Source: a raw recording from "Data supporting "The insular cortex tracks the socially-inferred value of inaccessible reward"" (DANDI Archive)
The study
The authors image the anterior insular cortex of male mice trained that a cue predicts chocolate milkshake, then give the cue with the reward out of reach while three, one or no other mice can get it. A test with innocuous and painful stimuli follows. They ask how the insula represents a reward only others can reach, and whether exclusion changes responses to pain.

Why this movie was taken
It is one of many such recordings, collected to compare stimulus responses across social conditions; this excerpt was not chosen for what it shows and may be uneventful. Awake wild-type C57BL/6J male Cage20-M3 (highest social rank) is in the touch and pain test after a tone-only control session (no mouse could reach the milkshake). A one-photon miniscope images GCaMP7f (brighter when neurons are active) through a GRIN lens. Left: fluorescence. Right: dF/F of the same field against each pixel's 25th percentile in the clip, -3.8% (black) to +32% (white). The clip runs 0 to 59.7 s, 18.4 min into a 22 min recording; 200 frames, about 0.3 s apart, each averaging 3 raw frames. Hot water is logged at 14.8 s (approximate). The stored movie was motion-corrected and apparently spatially filtered: dF/F is relative, and dark halos may be artefacts. Bleaching is uncorrected. Scale not recorded; orientation uncertain.

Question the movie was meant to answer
Does activity in the imaged insular field change around the hot water stimulus, and if so where, when and in which direction?

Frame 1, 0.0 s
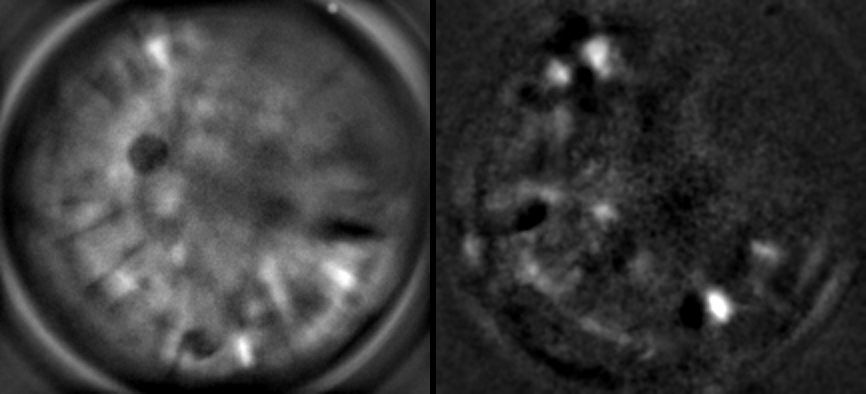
The anterior insula is a cortical hub where taste, visceral, thermal and nociceptive inputs meet signals about motivation and social context. In this awake mouse, neurons carry GCaMP7f: when a cell fires, calcium enters through voltage-gated channels, binds the sensor and brightens it. In fly visual neurons the sensor's own signal halves in about 0.3 s [PMC10060165], so a slower fade means that calcium lingers in the cell or that spikes continue. Through the GRIN lens, somata appear blurred over a glow of neuropil and out-of-focus cells, and the lens's off-axis aberrations can smear cells near its edge [PMC12048154]. Blood vessels, whose haemoglobin absorbs light, probably cast the dark streaks and round shadows. The hot water, due near 14.8 s, should excite skin heat nociceptors, whose signals reach the insula through spinal cord and thalamus; the test is whether insular cells are recruited or suppressed.

Before the stimulus, the network is already active but sparsely so. One compact source near the lens margin and a pair near the opposite margin stand well above their own low baselines, consistent with a few cells or small clusters firing, while weaker patches lie between them and much of the field stays near baseline. This is probably ongoing activity, though earlier stimuli in the session could contribute. The dark spots beside active sources cannot be read as inhibition, since filtering or residual brain movement could produce them.

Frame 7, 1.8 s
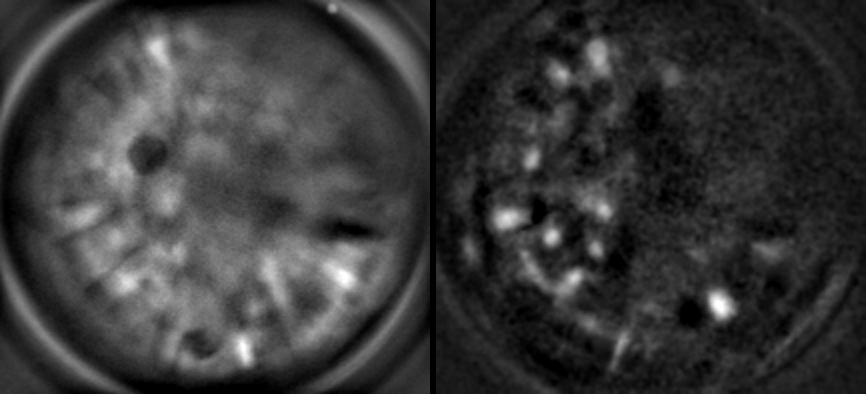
A local group of insular neurons is being recruited on one side of the field, about 13 s before the logged hot water, so this looks like ongoing activity or a response to something unlogged rather than to heat. The cells join in staggered order. Two small soma-like sources emerge by about 0.6 s, a larger one near the lens margin climbs from 0.9 s to become the strongest of the group, and another appears at about 1.5 s. GCaMP7f rises within a few hundred milliseconds of a brief burst, so growth over about a second suggests continued spiking that adds calcium faster than it is cleared. Shared input or local excitation could link these cells, but the movie cannot separate the two.

Meanwhile the pair at the upper margin fades, as expected if its firing has slowed, while the strong source near the lower margin stays active. Because some cells brighten as others dim, a uniform illumination change is unlikely. The thin streak near the lower margin is more probably slight brain movement. The pre-stimulus baseline is therefore not steady.

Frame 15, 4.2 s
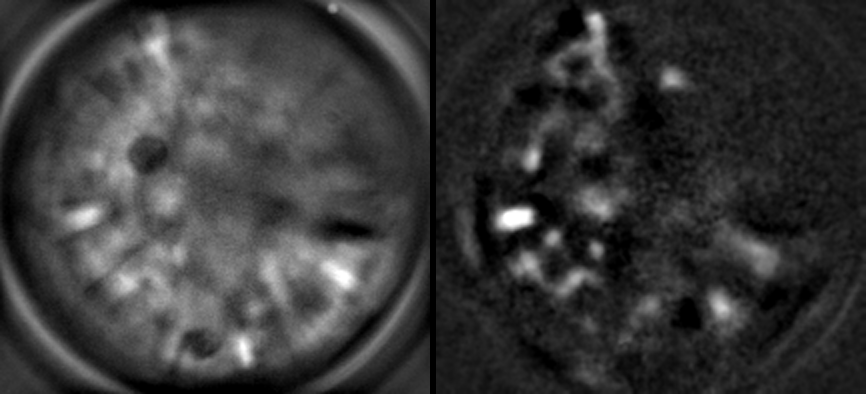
Different insular cells are now gaining and losing activity on separate schedules, still more than 10 s before the logged hot water. The strongest member of the recruited group, near the lens margin, keeps brightening to 4.2 s, reaching about 37% above its own baseline in the fluorescence. One burst would peak sooner, so this cell, or a tight cluster, is probably spiking repeatedly. Two smaller soma-like neighbours dim slightly by 3.9 s, so the group is not driven as one unit.

Across the field, the earlier strong source near the lower margin falls smoothly by nearly half in about four seconds. That shape fits calcium clearing slowly from a cell whose burst has ended, although sparse continuing spikes could also stretch it. A compact source near the upper pair rises by 2.7 s and then partly fades, while a broader patch grows near the opposite margin, perhaps from out-of-focus cells or neuropil.

The upper pair fades in the same smooth way as other cells while neighbouring sources join beneath it, drawing branching ridges. Filtering between crowded cells probably deepens the dark patches there, and the rest of the tissue barely shifts, so the fading is likelier to be falling calcium than movement.

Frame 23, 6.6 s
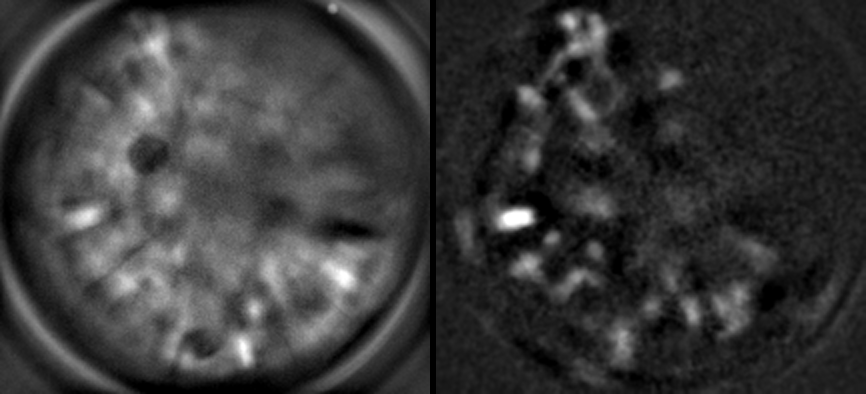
Insular activity is being handed between cells rather than rising as a whole, still about 8 s before the logged hot water. Near the lower margin, a compact source emerges by 5.1 s beside the earlier strong one, where a dark spot had been, and also brightens in the fluorescence, consistent with a newly firing cell. The strong source has meanwhile become a broader, patchy cluster, perhaps because overlapping neighbours joined in. Another source farther along that margin rises by 6.3 s, and one near the upper side margin grows from about 5.1 s.

The strongest cell or cluster sits near the ceiling of the dF/F display, but its fluorescence peaks at about 4.5 s and has begun to ease by 6.6 s, so calcium entry no longer outpaces clearance. Its small soma-like neighbours and the broad patch opposite fade over about two seconds. This is slower than the sensor itself should decay, but since fading sources across the field share it, slow calcium clearance is as likely as tapering spikes.

The upper ridges rearrange into two lobes as further sources join, probably neighbouring cells that the optics cannot fully separate.

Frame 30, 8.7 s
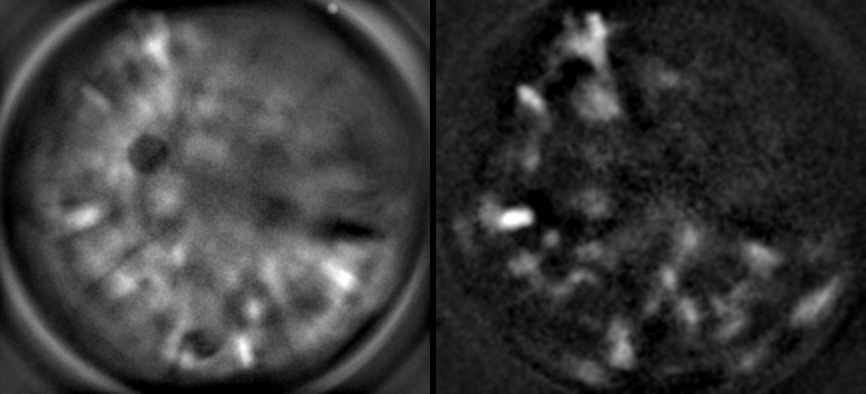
Activity is building in two parts of the insular field at once, still about 6 s before the logged hot water. In the lower field, a diffuse glow from about 7.8 s gives way by 8.7 s to several compact sources. This fits neuropil input or out-of-focus firing followed by spiking in focused cells, though the movie cannot show that one drives the other. In the cluster at the upper margin, two sources begin to climb steeply at about the same time, while the quiet sector opposite stays flat. Shared input could link the two regions, and it shows that joint recruitment occurs here without heat. The neighbouring patchy cluster fades meanwhile, so nearby cells are not following one schedule.

The source near the upper side margin brightens quickly to about 7.2–7.8 s, then dims slightly, as expected if a burst of firing has ended. The strongest source remains bright but is slowly losing calcium, its fluorescence having fallen from about 37% to 30% above baseline since 4.5 s.

An elongated patch near the lower opposite margin rises along the lens edge, and a rounded patch replaces a streak below the upper ridges. Both could be cells firing; off-axis aberration of a GRIN lens can stretch a cell at its edge.

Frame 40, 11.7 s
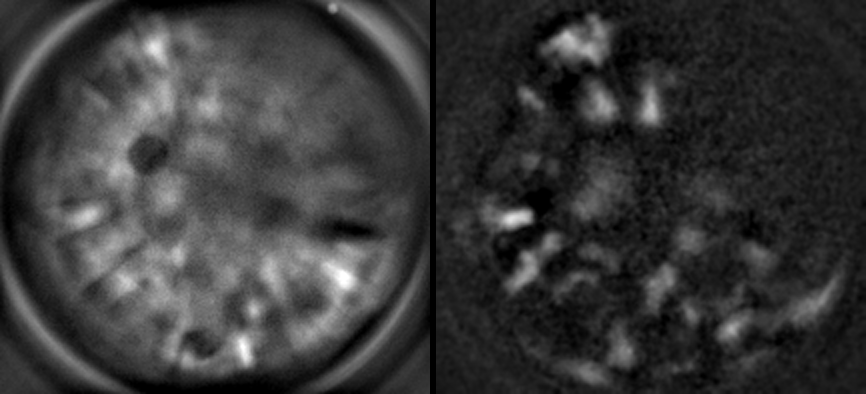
The cluster at the upper margin of the insular field reaches its strongest activity, about 5 s before the logged hot water, and then subsides as new sources appear in the upper interior. Two neighbouring sources there climb steeply from about 8 s to near the display ceiling by 9.3–10.2 s, as expected if tightly packed cells fire together. Beside the rounded patch, a faint diffuse glow narrows by 9.6 s into a compact source that strengthens through 11.7 s and also brightens in the fluorescence. Its two-second climb suggests a cell or tight cluster firing repeatedly. The rounded patch holds its place and shape, as a firing source should.

The lower group peaks at different times, mostly around 9.0–10.8 s, and then weakens, while the upper side-margin source fades steadily. The strongest source also dims slightly as its neighbours brighten from 10.8 s.

A broad central glow appears by 11.1 s, probably neuropil or out-of-focus cells. The elongated marginal patch stretches along the lens edge. The tissue around it does not shift comparably, so further cells joining along the edge, smeared by the lens, are likelier than brain movement.

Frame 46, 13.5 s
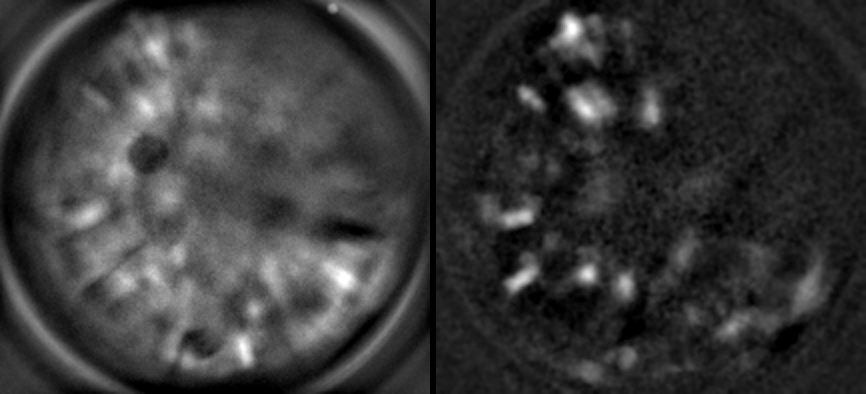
A new set of insular cells begins to fire, about 1 to 3 s before the logged hot water. Roughly a dozen sources start between about 11 and 13.5 s, on both sides of the field, though no more densely than in the bouts near 2 s and 8 s. In the lower interior, a faint curved ridge condenses into a compact source from about 12.6 s, and a second appears beside it at 12.9 s. Both strengthen through 13.5 s, as expected if two cells or tight clusters are spiking in near unison. Their elongated neighbour toward the lens margin peaks around 12.9 s, then eases.

The rounded upper patch widens from 12.6 s as its flank brightens, probably because an adjacent cell joins. The small source nearer the margin jumps by 13.5 s, firing again where it had fired near 7.5 s, and the upper lobes give way to one bright spot as another cell there climbs steeply. The patch along the opposite lens edge also strengthens.

The central glow and much of the lower group fade, and the strongest source dims slightly, so the field does not rise as one. Because the stimulus time is approximate, approach or early contact cannot be excluded, but similar bouts occurred well before it.

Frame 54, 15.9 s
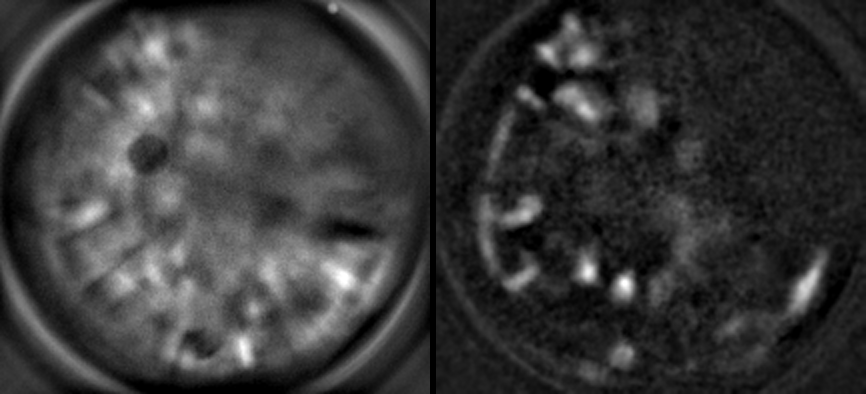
Around the logged hot water, the insular field shows no abrupt, field-wide recruitment; the bout that began near 12 s continues, mostly on the upper side. An arc along the upper-side lens edge, faint from 12.6 s, strengthens from 14.1 s and reaches about 10% above baseline by 15.9 s. The patch at the opposite edge peaks near 15 s at about 20% and then eases. The lens rim and quiet tissue stay still, and the small displacement left in the recording could produce changes of only a few per cent there. Cells or processes firing at the edge, stretched by the lens's astigmatism [PMC12048154], therefore explain these contours better than a brain shift does.

Other cells follow their own course. The second lower interior source peaks at about 14.7–15.0 s, so its rise precedes the log time. The rounded patch's flank joins by 14.4 s, then the pair dims. A source near the lower margin begins at about 14.4 s and peaks near 15.3 s, the upper spot gives way to lobes from about 15.6 s, and a faint central glow spreads by 15.6 s. This glow could be early neuropil input evoked by heat, but similar glows came before the stimulus. New transients start at an ordinary rate for this clip.

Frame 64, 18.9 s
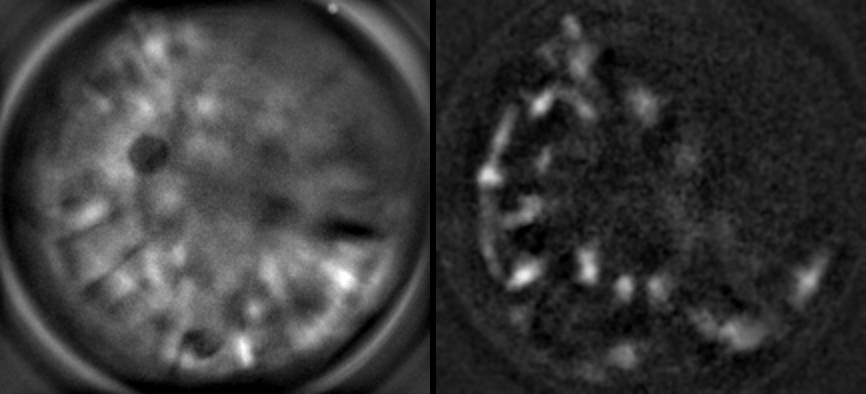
About 2 to 4 s after the logged hot water, more insular sources join on the side bordered by the arc, but one after another. The source at the arc's lower end brightens sharply by 16.5–16.8 s and stays bright. A small neighbour farther up appears by 16.8 s and fades by 18.9 s, a spot on the arc itself grows to about 18 s and persists, and another beside the rounded patch peaks near 18.0 s. This sector's mean activity is at its highest near 17 s, so a delayed, local heat response is possible. However, its rise began near 12.6 s, before the log time, and similar sequences preceded the stimulus. The arc keeps brightening steadily while the tissue around it holds still, as expected of firing cells or processes at the lens edge; the rounded patch becoming an arch probably reflects cells of the group rising and fading out of step.

Elsewhere, the second lower interior source dims as another beside it rises by 16.5 s, and the strongest source of the early bout goes on losing calcium. At the opposite lens edge, the marginal source dims to about 18 s and then brightens again as a broad patch emerges along the lower margin. These opposing changes argue against uniform recruitment. The central glow fades, giving little support to a sustained heat-evoked input there.

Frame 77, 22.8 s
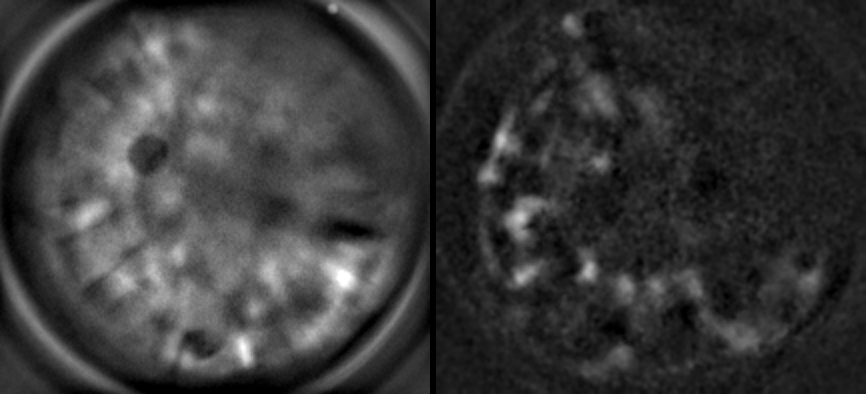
Four to eight seconds after the logged hot water, most of the recently active insular cells are fading, with no sustained recruitment. The marginal source opposite the arc and the broad lower-margin patch are brightest around 19.5 s, then fade over the next few seconds. The rounded patch, the lower interior pair and the source at the arc's lower end decline too, and the arc itself peaks near 20.5–21 s before it eases. These smooth, slow declines look like calcium clearing after earlier bursts, since sources that fired well before the stimulus faded in the same way. A late heat-evoked suppression is not needed to explain them.

Some cells run against this trend. Inside the arc, the strongest source of the early bout, down to about 10% above baseline near 19 s, climbs back to about 20% by 22.5 s while an elongated source beside it grows and extends toward it, probably as an adjoining cell starts firing. A bulge beside the upper arc follows from 21.6 s. Two small interior sources stand out only at 22.8 s, too recently to judge.

The arch fills into a broad patch by 21.0 s, then dims, while a dark spot beside a round vessel-like shadow comes and goes. Local vessel or tissue movement may explain that spot, so it is poor evidence of inhibition.

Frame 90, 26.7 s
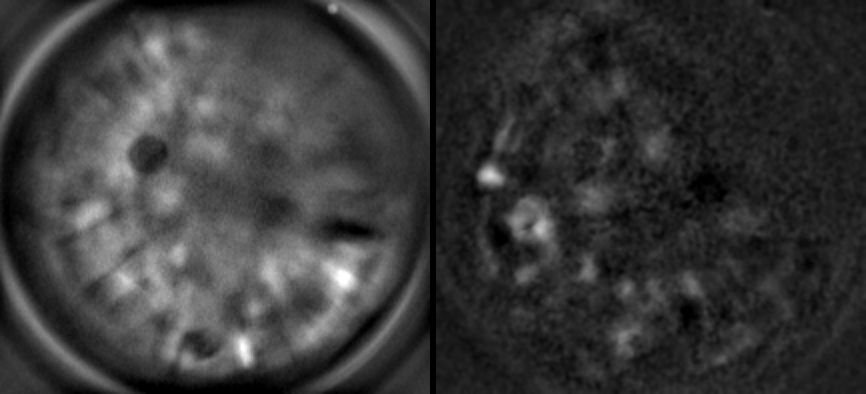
Eight to twelve seconds after the logged hot water, insular activity contracts toward a few cells on the arc side while the rest of the field quietens. The marginal source opposite the arc falls close to baseline and the lower-margin patch thins to a streak, then fades. Calcium is still clearing from cells that fired between about 12 and 20 s, and small new transients start only somewhat less often than before, so this quietening is weak evidence of heat-driven suppression.

One small interior source disappears by 24.0 s as a broader, rounder one rises beside it within about a second, also brightening in the fluorescence. It then dims over about two seconds, fitting a brief bout of firing, perhaps in a slightly out-of-focus cell or cluster. The spot on the arc brightens sharply by 25.5 s and stays bright while the arc beside it fades, so it is probably a separate cell firing again.

The elongated source closes into a ring, whose inner flank brightens by 26.7 s. It is about twice as wide as nearby soma-like sources, so several cells around a vessel or other gap are likelier than one soma, though filtering could deepen its centre.

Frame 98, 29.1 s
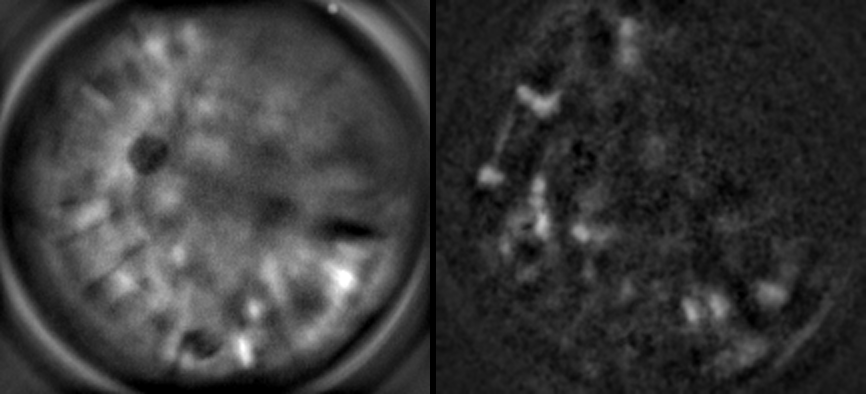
Twelve to 14 s after the logged hot water, the quiet phase ends as insular activity returns in scattered spots. Several begin between about 26.5 and 27.6 s, which could reflect shared input; no comparable displacement of the lens rim or quiet tissue accompanies them. A thin streak parallel to the lower lens edge also appears and strengthens, perhaps from a source smeared at the edge.

The firmest candidate for firing is a lower interior source, which brightens within about 0.6 s, also in the fluorescence, where a dark spot had been. It is the same place that lit up near 5 s, so this is probably one cell firing again after a silence that the dark spot marked. It dims gradually, and its neighbour, at the site of the strong source that opened the clip, joins by 29.1 s, while a source toward the lens margin climbs until 28.8 s.

Near the upper end of the arc, a V-shaped pair strengthens to 28.2 s. One arm is the small side-margin source, which had already fired near 7.5 and 13.8 s with the same outline, so firing is likelier than movement. The ring fades except its inner flank, which extends into a beaded column, supporting several separate sources over one soma. This late, patchy return resembles pre-stimulus activity and is weak evidence for a heat response.

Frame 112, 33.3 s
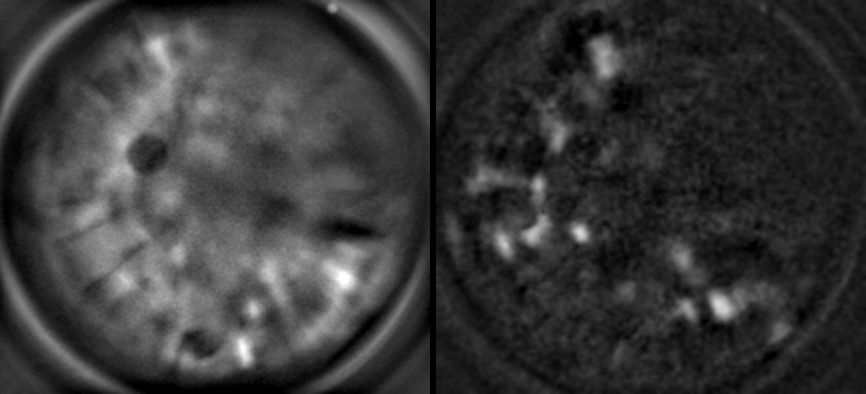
Fourteen to 18 s after the logged hot water, insular activity concentrates in a few cells rather than spreading. The lower interior neighbour that joined by 29.1 s peaks at 30.6 s, at about 40% above baseline in the fluorescence, then dims smoothly by 33.3 s. Its position and outline match the strong source at the start of the clip, so the same cell or tight cluster has fired twice, about half a minute apart, and lost calcium at a similar pace each time. Its partner fades and partly recovers, so even adjacent cells keep separate schedules. A slanted column rises beside them by 30.6 s and strengthens to 31.8 s, probably further cells or a process.

The interior source beside the beaded column sharpens by 29.7 s and holds for about two seconds before dimming slightly, probably from repeated firing.

From 32.7 s, the upper patch brightens beside new dark spots. It climbs by about 17% within two seconds, which suggests firing. A real but very small brain shift comes at about 33.0–33.3 s, when the lens rim and quiet tissue step together and thin rim contours appear. The stretching of the arc spot into a line and the darkening at that moment are therefore weak evidence of firing or inhibition.

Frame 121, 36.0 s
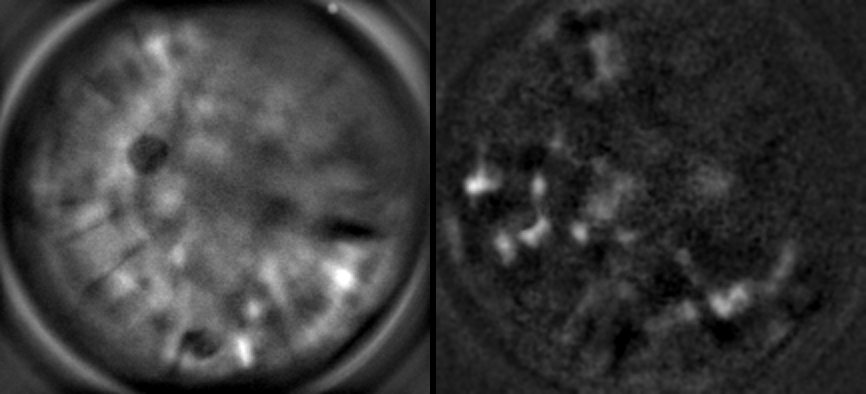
Nineteen to 21 s after the logged hot water, insular activity turns more diffuse in the interior while several focused sources quieten. A glow several somata wide emerges beside the sharp interior source by 34.8 s and persists, and a second, fainter patch appears across the field by 36.0 s. This fits neuropil input or out-of-focus cells firing. Similar glows preceded the stimulus, so a late heat response is poorly supported.

Few strong new transients start, so cells that fired earlier simply lose calcium: the sharp interior source dims slowly, and the slanted column's upper end fades. The bright lower interior source gains an adjoining lobe by 34.2 s, where a neighbour probably fires, before both weaken.

The line on the arc fades as its spot becomes compact and strengthens through 35.4 s, so firing there is plausible. A curved ridge extends from the lower pair toward the lens margin after 34.8 s, and streaks and dark patches appear nearby. The field as a whole does not shift then, but local tissue movement or filtering between sources remains possible, so that darkening is not good evidence of inhibition.

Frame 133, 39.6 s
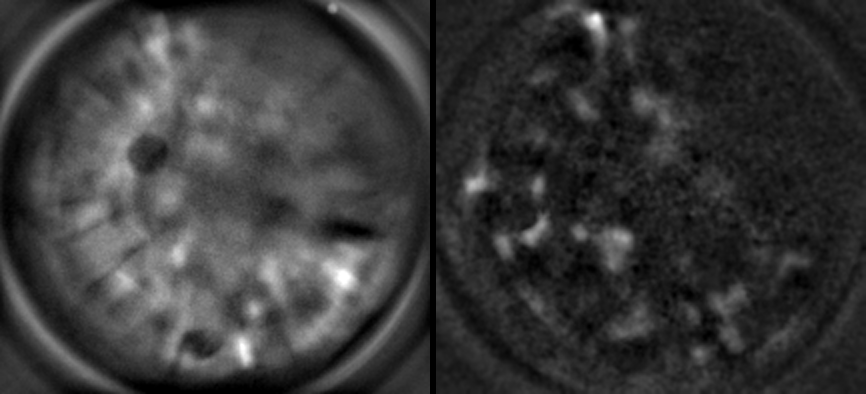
Twenty-one to 25 s after the logged hot water, insular activity passes to new interior cells as the diffuse glow fades, again without field-wide recruitment. Beside the sharp interior source, a small soma-like source brightens by 36.6 s and a second appears below it by 37.8 s. By 39.0 s they merge into a broader patch that stays bright, probably because neighbouring or out-of-focus cells join. Toward the upper side, two more sources emerge between about 37.2 and 38.4 s and also brighten in the fluorescence, supporting real firing.

The lower pair fades while a lobe rises by about 20% to 37.8 s where a dark spot had been, then dims, which fits a neighbouring cell firing. The spot at the upper lens edge jumps by nearly 30% between 37.8 and 39.3 s beside a dark patch. The field does not shift with either, so firing is the likelier cause, and the dark patch may be a filtering halo.

This late, staggered turnover resembles pre-stimulus activity and gives little evidence of a heat response.

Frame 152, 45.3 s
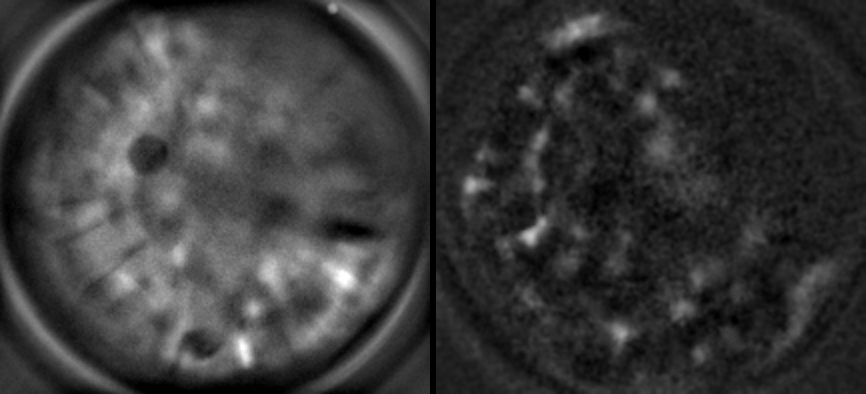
Twenty-five to 30 s after the logged hot water, two lower insular sources become active almost together as the merged interior patch beside them fades over several seconds. Near the lower margin, a faint broad patch condenses into a bright compact source, while a rounder soma-like source appears beside it by 40.5 s. They are brightest between 40.8 and 41.4 s, then dim slowly, consistent with short bouts of spiking followed by slow calcium clearance. Shared input could explain the timing, but coincidence is also possible.

On the arc side, the spot on the arc brightens and then eases, the small side-margin source near its upper end fires once more and peaks around 43.5 s, and the beaded column fills in by 44.4–45.3 s, perhaps as neighbouring cells join.

At the upper lens edge, the bright spot extends into a bar by about 41.4 s as two further sources climb by 20% or more over one to three seconds, and a curved band reappears at the opposite edge by 43.5 s, where one had formed around 14 s. Cells near the edge, stretched by the lens, explain this better than brain movement, since quiet tissue stays still. Nothing here indicates a late, field-wide heat response.

